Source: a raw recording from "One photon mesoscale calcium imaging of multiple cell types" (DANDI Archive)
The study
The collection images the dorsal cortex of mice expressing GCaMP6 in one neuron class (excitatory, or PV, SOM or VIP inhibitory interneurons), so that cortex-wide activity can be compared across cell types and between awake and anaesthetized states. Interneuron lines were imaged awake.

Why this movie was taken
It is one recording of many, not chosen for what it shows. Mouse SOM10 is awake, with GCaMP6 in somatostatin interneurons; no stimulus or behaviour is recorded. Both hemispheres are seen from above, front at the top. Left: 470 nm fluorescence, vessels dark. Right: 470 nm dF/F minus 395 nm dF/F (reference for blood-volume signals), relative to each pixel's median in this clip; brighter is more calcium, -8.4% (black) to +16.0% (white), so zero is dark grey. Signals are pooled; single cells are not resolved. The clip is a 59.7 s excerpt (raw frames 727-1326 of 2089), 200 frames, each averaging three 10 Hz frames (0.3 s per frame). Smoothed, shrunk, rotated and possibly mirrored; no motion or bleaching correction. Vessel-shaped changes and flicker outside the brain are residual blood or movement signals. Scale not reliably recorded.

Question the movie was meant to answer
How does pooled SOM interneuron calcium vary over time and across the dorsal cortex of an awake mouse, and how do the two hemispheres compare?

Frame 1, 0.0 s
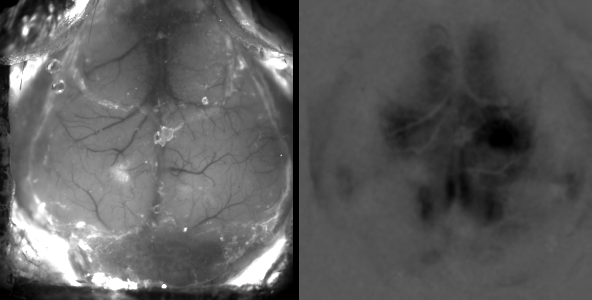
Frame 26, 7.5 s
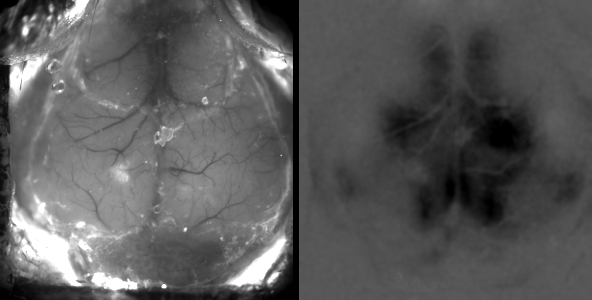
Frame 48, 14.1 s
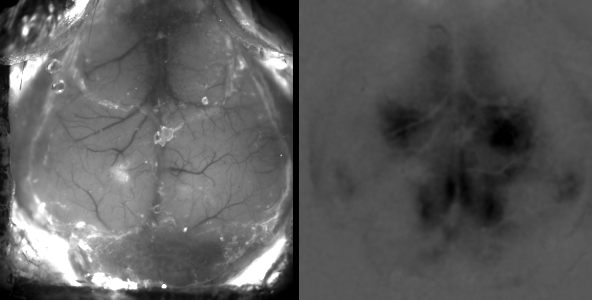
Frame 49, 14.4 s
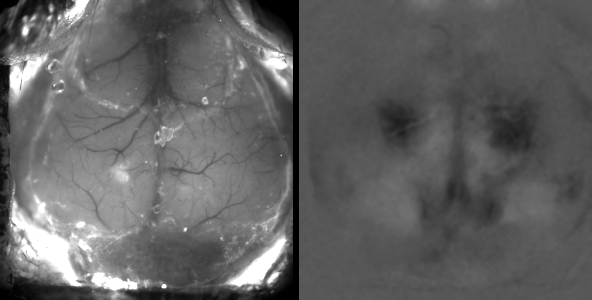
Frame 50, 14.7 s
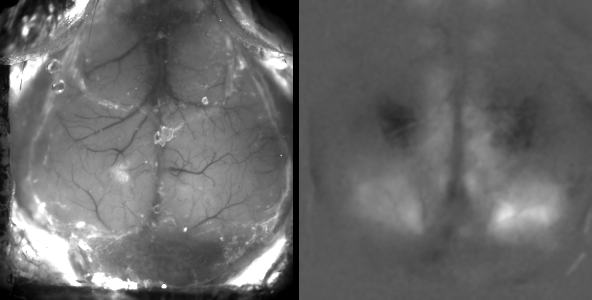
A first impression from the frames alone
One sensorimotor site is lowest at rest, brightest in the strongest bout, yet a hollow during moderate activity. Seen: the deepest point of the opening lull, the saturated centre at 34.8-37.2 s and the small pit at 23.7-25.5, 42.6, 47.7-49.2, 56.1 and 59.7 s all lie in nearly the same place, with the peak perhaps slightly medial to the pit. The notes treat lull, peak and hollow separately; together they suggest a local SOM population with a large range and a different input-output relation from its rim: suppressed until drive is strong, then over-recruited. Inference: strong VIP or other local inhibition, a high threshold for facilitating pyramidal input, or a body-part representation engaged only in some movements while its neighbours serve others. The pit at 53-56 s formed without strong local firing just before it, which weakens adaptation and delayed blood volume as full explanations. A local optical or expression difference could enlarge both positive and negative excursions, but would not by itself make a hollow while the rim is positive.

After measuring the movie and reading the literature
Cortical "hollow" depends on the chosen zero
A spot in one mouse's sensorimotor cortex looks dark while its surroundings are active, but in the blood-corrected signal measured from the animal's quietest period it rises about as much as its surroundings, and more in some bouts, so the dark spot is probably largely a by-product of the chosen zero.

First, what could not be tested or came out against my reading. Behaviour, true 395 nm traces, unclipped values and the rest of the recording are unavailable. Without blood correction (470 nm alone, opening-lull zero) 37 of 62 hollow frames remain; with zero taken at 29-32.4 s all 62 remain; with a second lull as zero, 3 of 62 remain by local contrast but 32 of 62 by pit-minus-rim.

Somatostatin interneurons in this mouse stay quiet for 14 s and then fire in bouts. One site in the right sensorimotor patch is darkest in the lull, brightest in the strongest bout and often a dark hole between. As displayed, the hole is real: 62 of 151 later frames, 39 with an active rim, within a few pixels. It is not vessel shaped or a motion effect.

The first reader read this as local suppression until drive is strong. The processing suggests otherwise. Each pixel's zero is its median over an excerpt full of bouts, so a site with extra bout activity gets a raised zero. The lull shows the same local contrast (-1.15) as the hollows. Measured from the lull in the corrected signal, 0 of 62 frames keep the hollow, and pit minus rim averages +0.01%. An implanted 30% shortfall would have been seen. The hole at 53-56 s, which followed no strong firing, is then the resting imprint.

The baseline is not the whole story. If the site were simply a stronger copy of its rim, a median zero would give no hollow frames, against 53 observed by pit-minus-rim. So the site also has activity its rim lacks, above 2% in 55 of 151 frames. It follows the bout and not the level: at the same rim activity the site is 4.3% above the rim at 34.5 s and 2.8% below at 23.4 s, in median units. Its response ratio is nearly flat, with a modest rise to 1.27 at the highest 470 nm drive, so weak extra recruitment there stays open. A body part used only in some bouts would fit, but that is untested.

Excerpting (which fixes the median), display clipping and the 395 nm subtraction can all shape this picture; three-frame averaging is unlikely to make a hole lasting seconds (inference).

Two of two other SOM mice have high-range sensorimotor sites, and none shows the hollow. The record reports no result and no source paper was found. The nearest opened work shows that baseline choice changes widefield conclusions (PMC8032960). I claim nothing beyond this site in this clip, and put the explanation at 65-70%.

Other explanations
1. Threshold-like local SOM rule. For: 470 nm ratio 1.27 above rim 14% versus about 1.1 below; clipped peaks >=1.24. Against: flat ratio elsewhere, almost no gain from a curve, ratio already 1.40 at a modest rim of 7.7% at 33.3 s in 470 nm (10.8/7.7), opposite signs at one rim level. About 8%.
2. True slight under-response or adaptation late in bouts. For: small residual dips at 470 nm and with the second-lull zero; pit-rim falls late in both bouts. Against: lagged-rim models (1-12 s) do not beat a line; pit-rim is -1.6 at 16.5 s on a rise. About 12%.
3. Local blood, bleaching or reference drift. For: implied 395 nm pit-rim drifts from about +1 to -0.3 to -0.9, and 470 nm residuals depend on which lull is zero, as slow drift would give. Against: pit present at 470 nm before subtraction, not vessel shaped. Main cause about 12%; a contributor more likely.
4. Motion or focus: shifts <=0.05 px; under 2%.
5. Separate body-part field: compatible with, and a possible source of, the extra component; untestable without behaviour.

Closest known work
PMC8032960 (passages opened), nearest to the explanation: the choice of F0 strongly changes the interpretation of widefield calcium results. Same: baseline dependence. Differs: rat neurons and astrocytes, event detection, not spatial hollows.
PMC10216262 (passages opened), nearest to the biology: state modulation of SOM neurons differs between auditory and parietal cortex. Differs: cell imaging, other areas, running and pupil measured.
PMC13149988 (passages opened): motor-cortex SST cells with synchronized, action-locked calcium that changes with training. Differs: miniscope and task.
PMC12119086 (listing only, not opened): haemodynamic occlusion. PMC5030095 (abstract only, not opened): context-dependent SST responses in V1.
Left as new: only this one site's bout-dependent extra signal, in one mouse and one clip.

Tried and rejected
Inpainting the clipped lull from the 395 nm field returned the clipped value (-8.3) and added nothing. A normalized two-sided-site scan picked patch edges; 16% of active sites match the pit's normalized score, though its raw two-sided contrast is in the top 0.4%. Low-pass adaptation and time terms did not improve cross-validated error. Baseline plus fixed gain alone was rejected by simulation (0 hollow frames). Apparent 395 nm transients at the peaks come from top clipping and were not used.

